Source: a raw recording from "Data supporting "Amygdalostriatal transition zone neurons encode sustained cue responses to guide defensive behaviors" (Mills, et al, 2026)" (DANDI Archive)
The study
The authors record from the amygdalostriatal transition zone (ASt), between the amygdala and the tail of the striatum, in freely moving mice during a reward/shock tone discrimination task, with unpaired controls, or contextual fear conditioning. They ask how its Drd1a- or Drd2-expressing neurons represent threat and reward cues and how this relates to defensive behaviour.

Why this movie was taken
It is one of many trial recordings and was not chosen for what it shows. It covers one shock-tone trial (imaged trial 5 of 30) in male Drd1a-Cre mouse K035, trained on paired tones. One-photon Miniscope imaging of Drd1a-expressing neurons; the calcium indicator (unnamed) brightens when a neuron is active. Left: fluorescence, mostly out-of-focus glow. Right: local change from each pixel's 30th-percentile baseline in this clip, smoothed, diffuse background subtracted; active cells are bright spots, paired light and dark edges are residual motion. 140 frames, 0 to 28.07 s, about 0.2 s apart, 3 raw frames averaged each; authors' motion correction, cropped and enlarged. Tone starts at 8.9 s (nominally 10 s). Shock delivery is not logged; no reward-port entry detected. Tracked body speed was highest at about 17 to 20 s. Scale not recorded; orientation may be rotated or mirrored.

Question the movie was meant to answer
Does activity of individual Drd1a-expressing ASt neurons change around the shock-predicting tone, and if so in which cells, when and for how long?

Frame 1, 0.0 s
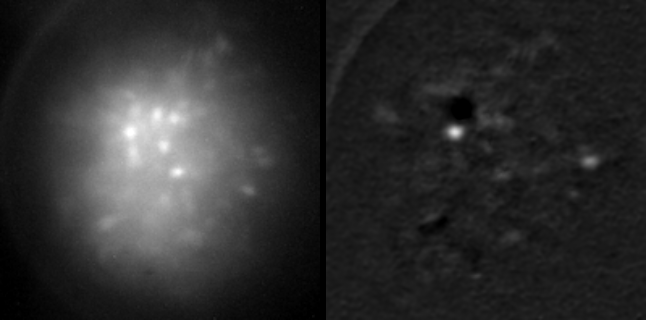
Drd1a-expressing neurons of the amygdalostriatal transition zone are probably mostly striatal-type GABAergic projection neurons. In striatum generally, such cells rest at hyperpolarised potentials and fire sparsely unless enough excitatory input converges from cortex, thalamus and amygdala, while dopamine acting on D1 receptors raises their excitability and supports plasticity at those inputs. Spiking lets calcium in through voltage-gated channels, so the indicator reports firing as a rise that outlasts the spikes. The trial asks which cells a shock-predicting tone recruits, and for how long, in a mouse that can also move or freeze.

The tone is still almost 9 s away, and the population is in sparse, uneven ongoing activity. One neuron in the central cluster is well above its own baseline and a second, isolated toward the periphery, is moderately raised; a few others are faintly so. Several neurons that look bright in raw fluorescence barely depart from baseline, so their brightness probably reflects indicator level or steady calcium rather than a current event. Beside the most active cell, a dark patch overlies a faint cell-like spot: probably a neuron now quieter than it will be for most of the clip, although residual motion could contribute.

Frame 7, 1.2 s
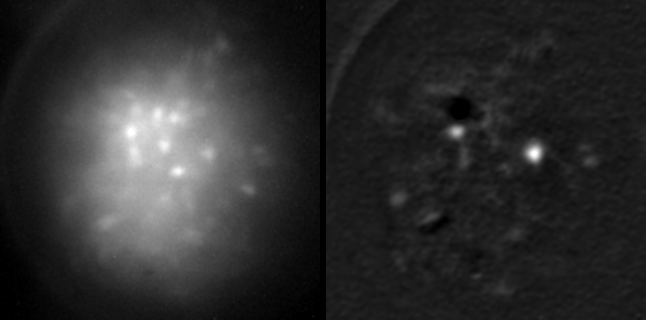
A previously quiet neuron between the central cluster and the peripheral cell has begun to fire. Its calcium signal emerges at about 0.4 s and climbs through every frame to 1.2 s, when it is the strongest in the field. In raw fluorescence it goes from nearly invisible to a distinct spot, so this is a real event in one cell and not tissue motion. A rise lasting about 0.8 s probably means a train of spikes whose calcium keeps adding up; in striatum, such trains often ride on a depolarised state driven by converging excitatory input.

The peripheral neuron fades over the same interval and the active central one dims slowly, as expected if their firing has stopped or slowed and calcium is being pumped out. A weaker cell on the opposite side of the cluster starts to rise at about 0.6 s. Active cells are thus turning over well before the tone, so a later rise in one cell need not be tone-driven. The dark patch persists, in keeping with a neuron below its usual level.

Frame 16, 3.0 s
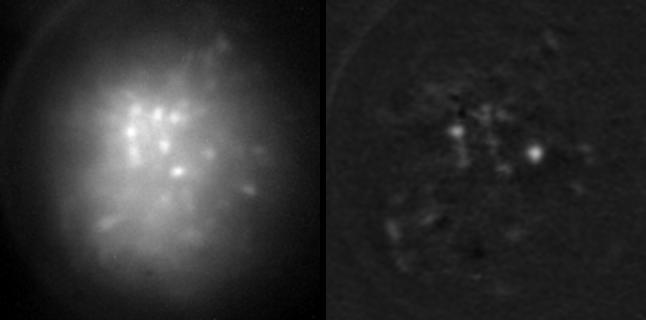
The neuron beneath the dark patch has probably resumed firing. Its deficit holds until about 2.4 s, then shrinks sharply and is almost gone by 3.0 s, while a distinct cell body emerges there in raw fluorescence. The adjacent active neuron stays in place and changes little, which favours calcium entry into a previously quiet cell over tissue motion. Stronger excitatory drive or release from local inhibition could each explain this. The cell has so far only regained its low-end baseline.

The neuron that fired at about 1 s stays near peak until about 1.6 s, then fades smoothly but remains clearly raised at 3.0 s. Its spiking has probably slowed or stopped, with the tail set by calcium clearance and indicator unbinding, so signal duration overstates firing duration.

The weak cell across the cluster has also faded. The tone is still 6 s off, so these neurons are switching individually, without it.

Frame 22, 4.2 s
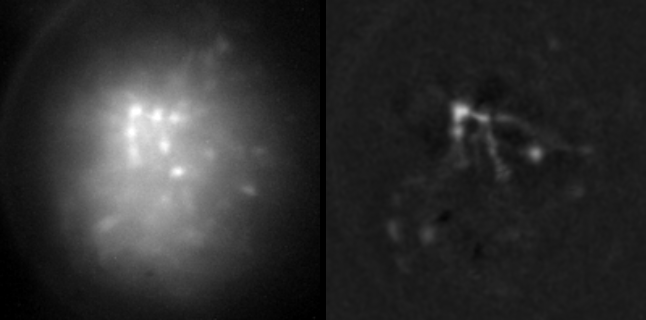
The neuron that had been quiet in the central cluster is now in a strong, sustained firing episode that probably engages its dendrites too. Its cell body brightens in every frame from 3.2 s, overtakes the fading peripheral neuron by about 4.0 s and is strongest at 4.2 s. This supports the earlier reading of the dark patch as a silent cell. Thin, branching processes running from it brighten over the same second without shifting, as expected of one arbor filling with calcium. In striatal projection neurons, back-propagating spikes and synaptic depolarisation open dendritic calcium channels and NMDA receptors. Processes of neighbouring cells could contribute where they overlap.

The adjacent neuron dims slightly, so the two are not rising together. The peripheral cell keeps decaying, about 3 s after its peak. A weak spot emerges far below the cluster from about 3.8 s, perhaps another neuron starting, though a dark patch beside it leaves motion possible. The tone is still almost 5 s away, so this recruitment is not tone-evoked.

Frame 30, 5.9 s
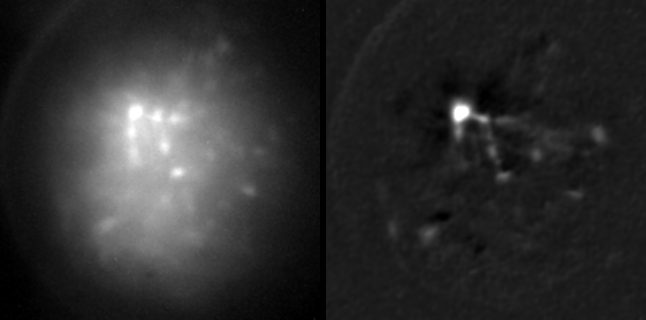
The central-cluster neuron keeps firing: its cell body gains calcium through the interval and is by far the most active spot by 5.9 s, almost 3 s after the rise began. Its spike rate probably still brings calcium in faster than the cell clears it; the soma's centre is at the display ceiling, but the glow around it, which is not, is still growing. The dendrite-like processes stay filled with it: the short one beside the soma brightens further, and the long branch and the one toward the periphery hold their level. Continued back-propagating spikes or synaptic drive could sustain them. Only the signal below the soma, near the adjacent fading neuron, weakens.

The first peripheral neuron is down to about a fifth of its peak. A neuron farther out starts to fire: a compact spot emerges at about 5.5 s and climbs steeply through 5.9 s, where tissue displacement predicts no change.

The weak spot far below the cluster holds from about 4.2 s and brightens again after 5.5 s, by more than the slight tissue shift would produce. A real neuron therefore remains likely, although the dark edge beside it allows some motion.

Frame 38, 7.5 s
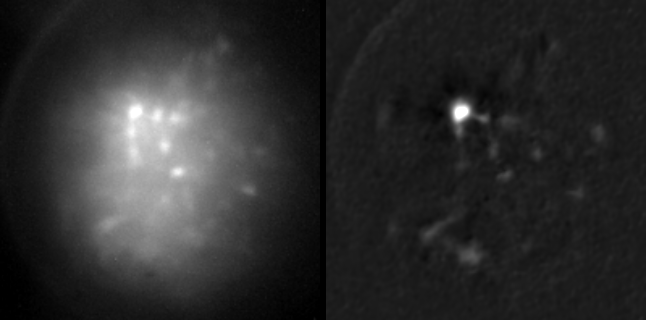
The central-cluster neuron stays strongly active, now more than 4 s after its rise began, but is past its peak. The glow around its saturated centre is greatest at about 6.1 s and then falls slowly. Its processes lose calcium faster: the short one beside the soma has lost about two fifths of its rise by 7.5 s, against about a sixth for the soma's surround. Thin dendrites clear calcium quickly because of their high surface-to-volume ratio, and weaker synaptic drive could add to this.

The neuron farther out completes a discrete transient. It peaks at about 6.1 s and loses half its signal in about 1.4 s, a steep rise and smooth fall that fit a short spike train followed by calcium clearance.

A different source appears far below the cluster at about 6.7 s and strengthens through 7.5 s. It is broad and lacks a strong dark partner, so it is probably a deeper, out-of-focus neuron beginning to fire. Nearby, the weak spot fades while an elongated streak brightens where the dark edge was. The tissue barely moves over this second, so calcium entering a process is at least as likely as settling. The tone is still 1.4 s away, so none of this is evoked by it.

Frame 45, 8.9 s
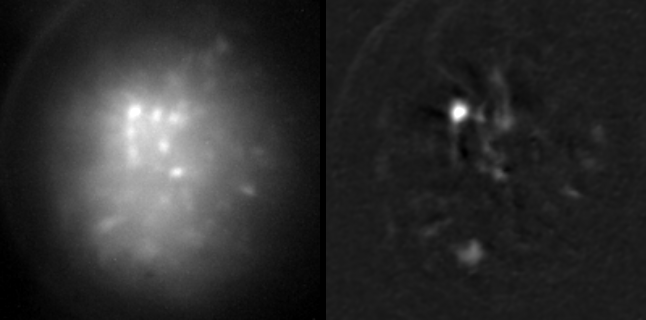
At tone onset the population carries over activity that began earlier. The central-cluster neuron is still the strongest, but its bright core shrinks gradually, so its firing has probably slowed and calcium is being cleared. About 6 s after its rise began, this residual calcium makes it a poor baseline for judging a tone response.

The broad source far below the cluster keeps gaining calcium until about 8.7 s, more than 2 s after it appeared, which supports a deeper neuron in sustained firing. The outer peripheral neuron that was fading at the start of the clip fires a second, smaller burst from about 7.8 s and peaks near 8.1 s, about 0.8 s before the tone. The nearby streak fades gradually.

A weak spot across the cluster dims until about 8.3 s, then brightens from 8.5 s with a curved process leading away from it. A neuron and its dendrite could be starting to fire, but a small sideways tissue shift begins at the same moment and darkens edges beside neighbouring cells, so part of this is displacement. Because it starts before the tone, the tone cannot have evoked it.

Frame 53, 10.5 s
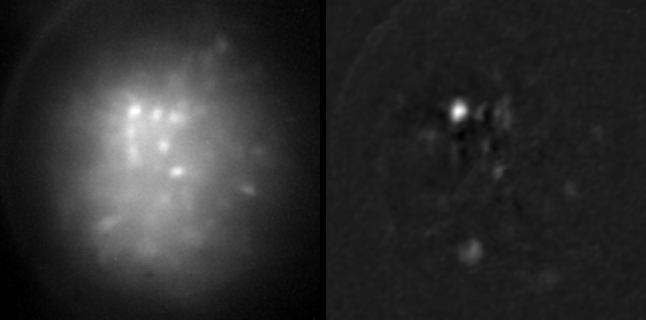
In its first 1.6 s, the tone recruits no strong new activity among the visible Drd1a neurons. The mouse is almost motionless, as it has been since about 4 s, so movement does not mask a response here. The population mainly winds down from events that began before the tone. The central-cluster neuron remains the most active, but its bright core keeps shrinking slowly with no inflection after onset, as expected if its firing has slowed and calcium is clearing. The deeper source far below the cluster also dims gradually, so its firing has probably slackened too.

The curved process and weak spot across the cluster fade over about 1 to 2 s, yet the sideways shift that appeared with them persists. Their fading therefore fits calcium clearing from a neuron and its dendrite better than tissue settling, with displacement adding to their first appearance.

Two faint, broad patches are new: one beyond the deep source, rising from about 9.3 to 9.9 s, the other beside the central neuron by about 10.3 s. Deeper neurons or neuropil may be gaining calcium there, late enough to follow the tone. The first has the steep rise of a transient and is the only candidate onset response, but it reaches only about a twentieth of a strong burst.

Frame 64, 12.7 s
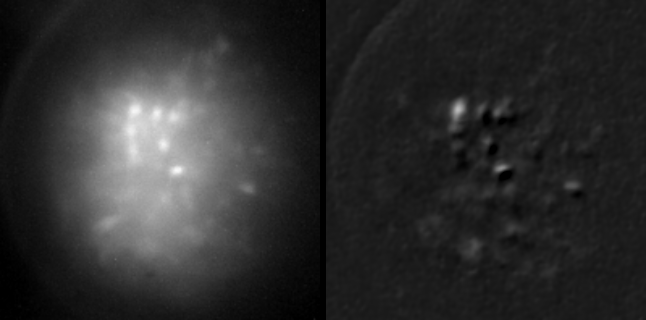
Almost 4 s into the tone, the visible Drd1a neurons still show no clear recruitment, and the activity carried over from before it keeps running down. The central-cluster neuron dims smoothly but is still the most active cell more than 5 s after its probable peak. The first peripheral neuron returned almost to baseline in about that time, so the central cell probably still fires at a falling rate, although its larger calcium load could also prolong the tail. The deeper source fades gradually too. Both faint patches considered at 10.5 s weaken by about 11.3 to 11.7 s, so neither became a sustained tone response.

Between 12.3 and 12.7 s, several neurons together gain a bright edge on one side and a dark edge on the other, including the peripheral one. Separate cells would not load calcium with the same polarity, so the brain has probably shifted under the lens, perhaps as the mouse moved. Faint new patches near the deep source cannot yet be read as firing.

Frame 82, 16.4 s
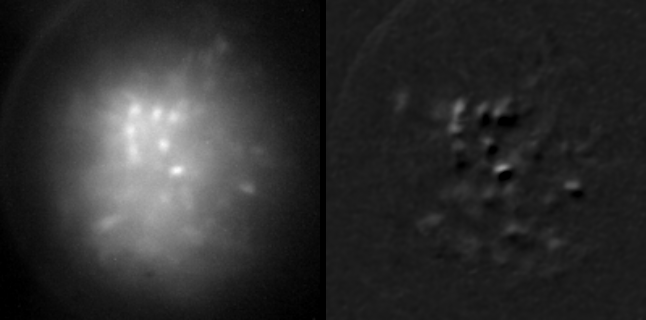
A second Drd1a neuron, directly beside the one that dominated the pre-tone period, fires briefly about 4 s after tone onset. Its signal starts to rise at about 12.7 s, matches its neighbour by 13.3 s, then falls by half in about 2.6 s and is still moderately raised at 16.4 s. The paired edges on other cells are weakening as it peaks, so tissue shift is an unlikely cause. It is probably the neuron that was active at the start of the clip. The burst coincides with the mouse's first clear movement after about 8 s of near-stillness. In the neighbouring ventral tail of the striatum, some D1R neurons fire when mice resume moving after freezing, more of them during a threat tone (PMC9897731), so this fits at least as well as a response to tone onset. Spontaneous firing remains possible.

The outer peripheral neuron, active at the start of the clip and again just before the tone, fires once more: it rises at about 13.9 s, peaks by 14.3 s and has halved about 1 s later. The original central neuron and the deep source continue to run down.

From about 14 s the paired edges deepen across many cells, easing slightly by 16.4 s, so the tissue has probably shifted again. The faint patch emerging outside the cluster could be movement or weak firing.

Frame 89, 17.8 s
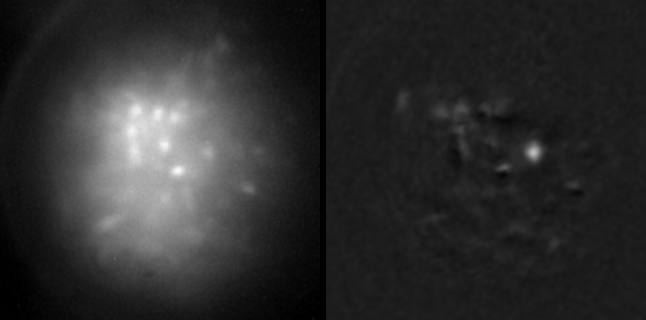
A single Drd1a neuron fires a discrete burst about 7.7 s after tone onset, without visible recruitment of its strong neighbours. Its calcium signal is faint at 16.6 s, climbs steeply to a peak at about 17.4 s and has begun to dim by 17.8 s, so its spiking has probably already slowed. A compact soma also emerges in raw fluorescence, with no dark partner, which makes calcium entry far more likely than tissue shift. By position it is probably the neuron that fired at about 1 s, so it can be active without the tone.

The burst starts close to the period of fastest body movement, so locomotor drive, late tone processing or a shock of unknown timing could each have excited it; one event cannot separate these.

The paired edges on other cells mostly fade by 17.8 s as the tissue settles back. The faint patch outside the cluster persists nonetheless, which now favours weak firing in a deeper neuron.

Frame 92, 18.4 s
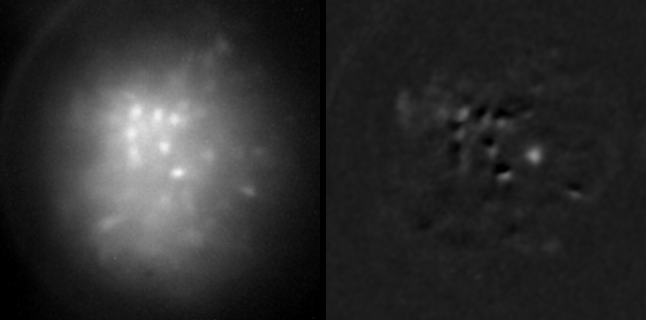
The Drd1a neuron that burst at about 17.4 s has probably slowed or stopped firing. Its soma dims in each frame to 18.4 s but remains the strongest in the field, as expected while calcium is pumped out and the indicator unbinds. No second strong burst joins it although the mouse is in its fastest movement period, so running does not broadly excite the visible cells here. This one cell could still be movement-linked.

The brain itself moves under the lens: paired edges nearly vanish at 18.0 s, then return by 18.2 s with reversed polarity on many cells and deepen by 18.4 s. These dark sides are therefore displacement, not neurons falling silent together.

The near-still moment at 18.0 s is a useful check. The patch outside the cluster and two soft spots at the cluster's near edge persist then without strong dark partners, supporting weak calcium activity in those cells or deeper ones. The two soft spots later weaken or become distorted, so their decline cannot be separated from the shift.

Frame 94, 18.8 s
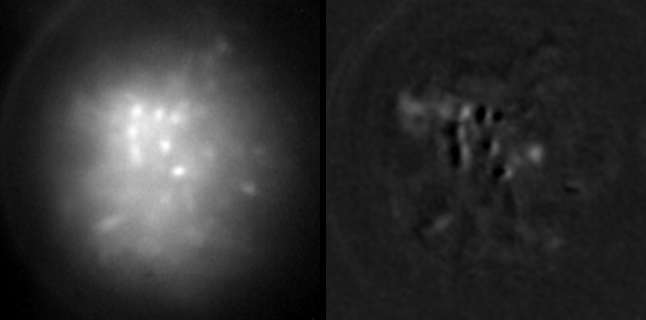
Drd1a neurons and neuropil beneath the focal plane probably brighten together, about 9.7 s after tone onset and close to the tone's nominal end. Fluorescence across the tissue rises by about 8% between 18.4 and 18.8 s, the largest diffuse rise in the trial so far. Fast movement alone is a poor explanation, because the mouse had already been moving fast for about a second without it. An unlogged shock is a likelier trigger: in two other shock-tone recordings of this dataset the whole field also brightens 9.7 to 10.5 s after tone onset, with many cells active in one of them, and in two unpaired recordings no comparable rise occurs there. In the neighbouring ventral tail of the striatum, many D1R neurons respond to footshock (PMC9897731). A change in focal depth or blood volume during the jolt could still supply part of the glow, since the brain is also shifting sideways.

The patch outside the cluster strengthens several-fold and spreads toward it. It was already present when the tissue was nearly still at 18.0 s, so its growth favours calcium in deeper cells or their processes. The sharp neurons show no matching set of bursts, so any shared drive has not yet made them fire strongly. The neuron that burst at 17.4 s keeps clearing calcium.

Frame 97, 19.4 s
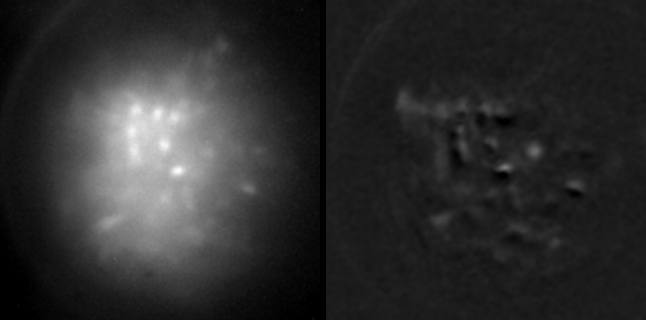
The tissue-wide brightening of Drd1a neurons and neuropil subsides quickly. By 19.4 s about two thirds of the rise is gone, and half of it goes within about 0.4 s, faster than the sharp cells here clear calcium. Brief calcium entry into thin neuropil processes could do this, but so could a passing change of focus. No visible neuron clearly starts a new burst between 18.8 and 19.4 s, although the mouse is still in its fastest movement period. The neuron that burst at about 17.4 s stays round and in place while its signal falls slowly, most simply through calcium clearance.

The patch outside the cluster peaks at about 19.0 s and falls with the diffuse glow, narrowing into a band. Displacement of the resting image predicts almost no change there, so its growth was probably largely a real local signal, although refocusing could contribute. Alongside the cluster, an elongated patch begins a slow rise.

The brain changes its direction of displacement. Sideways paired edges weaken through 19.2 s, and by 19.4 s several cells share a bright upper and dark lower edge. The brighter rims on the lower central neuron and the outer peripheral cell are therefore poor evidence of firing.

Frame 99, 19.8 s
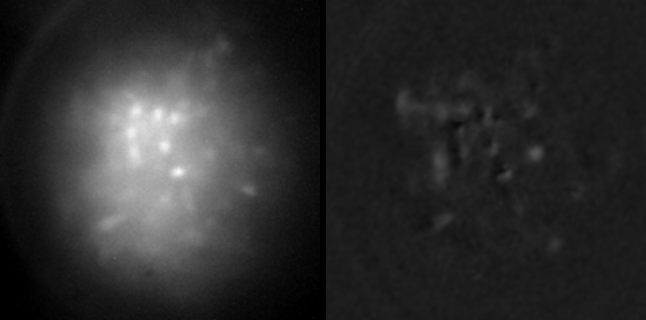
The brain settles back toward its resting position, which shows how few Drd1a neurons are strongly active late in the fast movement period. The paired edges change little at 19.6 s, then mostly collapse by 19.8 s. The bright rims on the peripheral and lower central neurons largely go with them, so those rims were displacement. The neuron that dominated before the tone is now only weakly above its clip baseline, yet in raw fluorescence it still exceeds its level before its long episode, so its calcium has not fully cleared.

The neuron that burst at about 17.4 s survives as a round, slowly dimming soma, consistent with calcium clearance about 2.4 s after its peak.

The elongated patch alongside the cluster strengthens from 19.4 to 19.8 s even as the dark edge next to it weakens. This favours a calcium rise in a deeper neuron or its processes, although a focal shift could contribute. The band outside the cluster also persists, weaker, supporting some real activity there. Both follow the tissue-wide brightening of 18.8 s, but neither can be tied to tone, movement or shock from this one trial.

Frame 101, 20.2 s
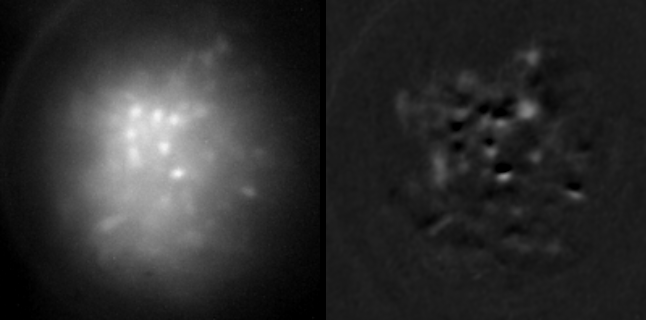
Two Drd1a neurons probably begin to fire almost together as the fastest movement period ends. One, at the edge of the cluster, is weak at 19.8 s and grows in both following frames into a broad, round spot with a faint matching glow in raw fluorescence. The other, farther out, starts at about the same time and climbs as steeply. The current displacement would dim that second site slightly rather than brighten it, so calcium entry is the better reading for both. A change in focal depth could also contribute.

The elongated patch alongside the cluster strengthens over the same frames, so at least three sources gain calcium within about 1.5 s of the tissue-wide brightening at 18.8 s. Shared drive after a probable shock, or from the change of movement, could produce this, as could coincidence.

The brain meanwhile moves in the opposite direction to 19.4 s: many cells now share dark upper and bright lower edges, and these rims again indicate displacement. The neuron that burst at 17.4 s fades faster than before, probably from calcium clearance plus the shift. The band outside the cluster weakens.

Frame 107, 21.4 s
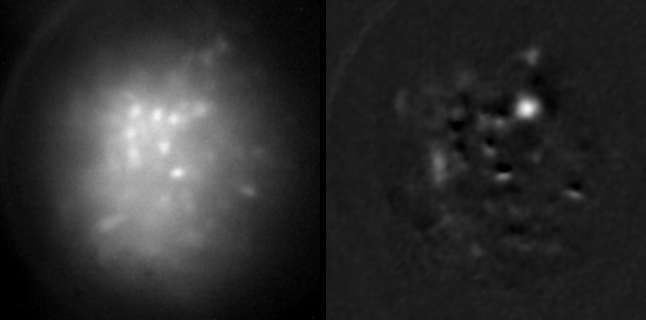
The Drd1a neuron at the cluster edge fires a real burst, and it is not alone. Its soma gains calcium in every frame to a peak at about 21.0 s and is dimmer by 21.4 s, and a distinct cell body emerges in raw fluorescence. The paired edges on its neighbours keep their polarity and mostly ease over this second, so displacement cannot readily explain the climb. A rise of just over 1 s suggests a spike train whose calcium summed before firing slowed.

The source farther out peaks about half a second earlier, near 20.5 s, and then decays smoothly while the shift stays similar, as a neuron clearing calcium would. The elongated patch alongside the cluster peaks at about 21.0 s, and the deep source far below rises weakly again. Several Drd1a neurons are thus recruited within about a second, 11 to 12 s after tone onset and just after fast movement ends. A response to shock, a change in movement or behavioural state, or chance overlap of spontaneous bursts all remain possible.

The neuron that burst at 17.4 s has nearly returned to baseline, about 4 s after its peak, so it does not take part.

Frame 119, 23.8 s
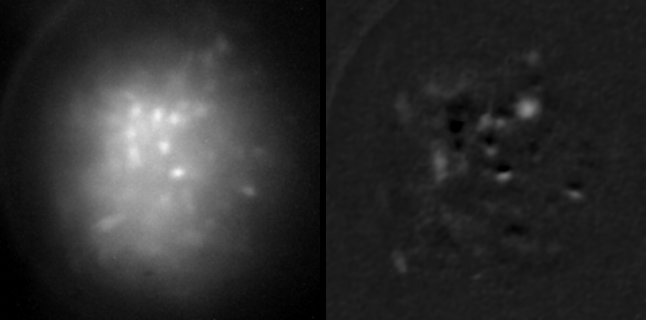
The Drd1a neuron at the cluster edge is recovering from its burst, and no strong neighbour takes over. Its soma stays round and in place while its signal falls smoothly from 21.4 to 23.8 s, by half about 2.4 s after its peak, with no second rise. Calcium clearance and indicator unbinding after firing slows would explain this, though a few late spikes could prolong it. The source farther out, active just before it, fades in parallel.

The brain nearly returns to rest at 22.2 s, then shifts again in the same direction. Paired edges almost vanish and reappear by 22.6 to 23.0 s. The two soft spots beside the burst neuron weaken and strengthen with them, so they are probably mostly displacement. The elongated patch survives the still moment and fades slowly, supporting activity in a deeper cell.

A small far-peripheral neuron probably fires as well: its signal rises from about 22.2 s to a broad peak near 23.4 s, at a place where displacement predicts no change. The same spot rose briefly at about 1.8 s, long before the tone, so it can be active without it.

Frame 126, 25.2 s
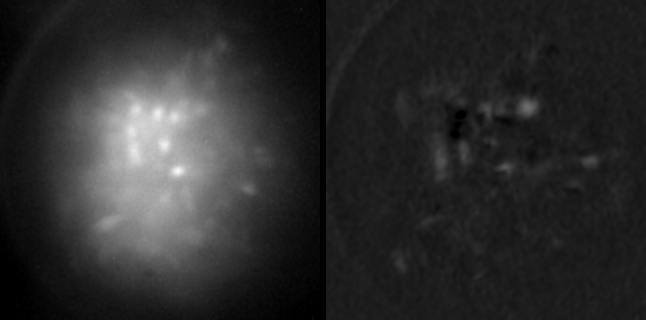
The Drd1a neuron at the cluster edge is still recovering, more slowly than the cell that burst at 17.4 s. Its soma dims only gradually and remains the strongest about 4 s after its peak, when the earlier cell was nearly back to baseline. It keeps its place as its neighbours' edges change, so the tail is real calcium. A few late spikes, a larger calcium load or slower clearance could prolong it.

The brain holds its displaced position until about 24.6 s, then nearly settles by 25.0 s and moves differently by 25.2 s. The soft spots beside the burst neuron weaken as this happens, so they were probably largely displacement. The far-peripheral spot instead fades smoothly through the change, as calcium clearance would. The elongated patch persists, supporting deep activity.

The outer peripheral neuron starts to fire again: its signal returns at 25.0 s and is clear at 25.2 s, at the place where it was active at 0 s and at about 14 s. It has no strong dark partner, and displacement predicts almost no change there. A faint strand toward the cluster could be its process or an effect of the simultaneous shift.

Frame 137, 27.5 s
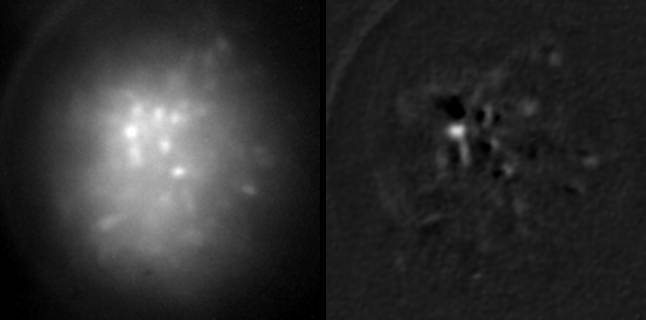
A Drd1a neuron in the cluster abruptly starts a strong burst, about 18 s after tone onset. Its position is dark at 25.2 s and shows no firing through 26.7 s. Calcium emerges at about 26.9 to 27.1 s and makes the soma the strongest in the field by 27.5 s. By position it is the neuron that fired at about 13.3 s. The matching cell body also brightens in raw fluorescence, while its neighbours show mainly sideways edges, so tissue shift alone cannot explain it. A steep rise from below baseline probably reflects a spike train after a quiet spell. The dark patch just above was already there at 26.5 s, before the burst; it lies on the neuron that dominated before the tone, whose long calcium tail has now run down below its average for the clip. This late, ongoing spontaneous activity fits at least as well as a delayed response.

The cluster-edge neuron keeps clearing calcium and is faint about 6 s after its peak. The outer peripheral neuron peaks at about 25.4 s, falls by more than half by 26.7 s and rises slightly again at 27.1 s, so it probably fired twice; its strand vanishes by 26.1 s and was probably mostly displacement. A small spot farther out from 27.1 s remains uncertain.

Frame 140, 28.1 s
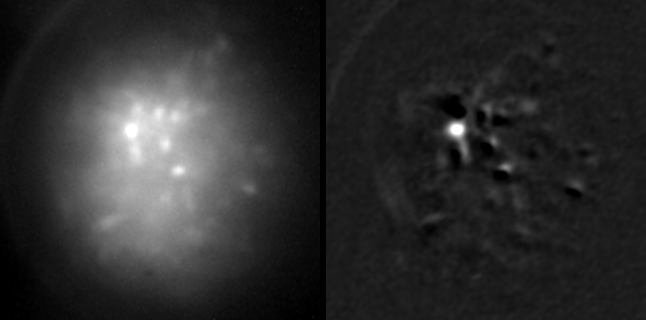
The Drd1a neuron that began bursting at about 27 s is still strongly active when the recording ends. Its soma gains calcium to at least 27.9 s and stays round, and it also brightens in raw fluorescence, consistent with a spike train adding calcium faster than the cell clears it. The last frames rise little, but the change display saturates from about 27.7 s, so a plateau could be hidden. The process below it brightens slightly and may be its dendrite, but the dark strip alongside leaves displacement possible.

The brain shifts again: neighbours turn from sideways edges to bright upper and dark lower ones. The dark patch above the burst neuron cannot be that neuron's own displacement edge, which would lie below it. A quieter neighbour fits, deepened by background subtraction beside a bright cell.

Across this trial, Drd1a neurons fired repeatedly before and after the tone with no clear shared response to its onset. The nearest to shared activity came later: a tissue-wide brightening at 18.8 s, near the tone's nominal end, then several cells rising together at about 20 to 21 s. One trial cannot separate shock, movement and delayed tone coding; repeated trials are needed.

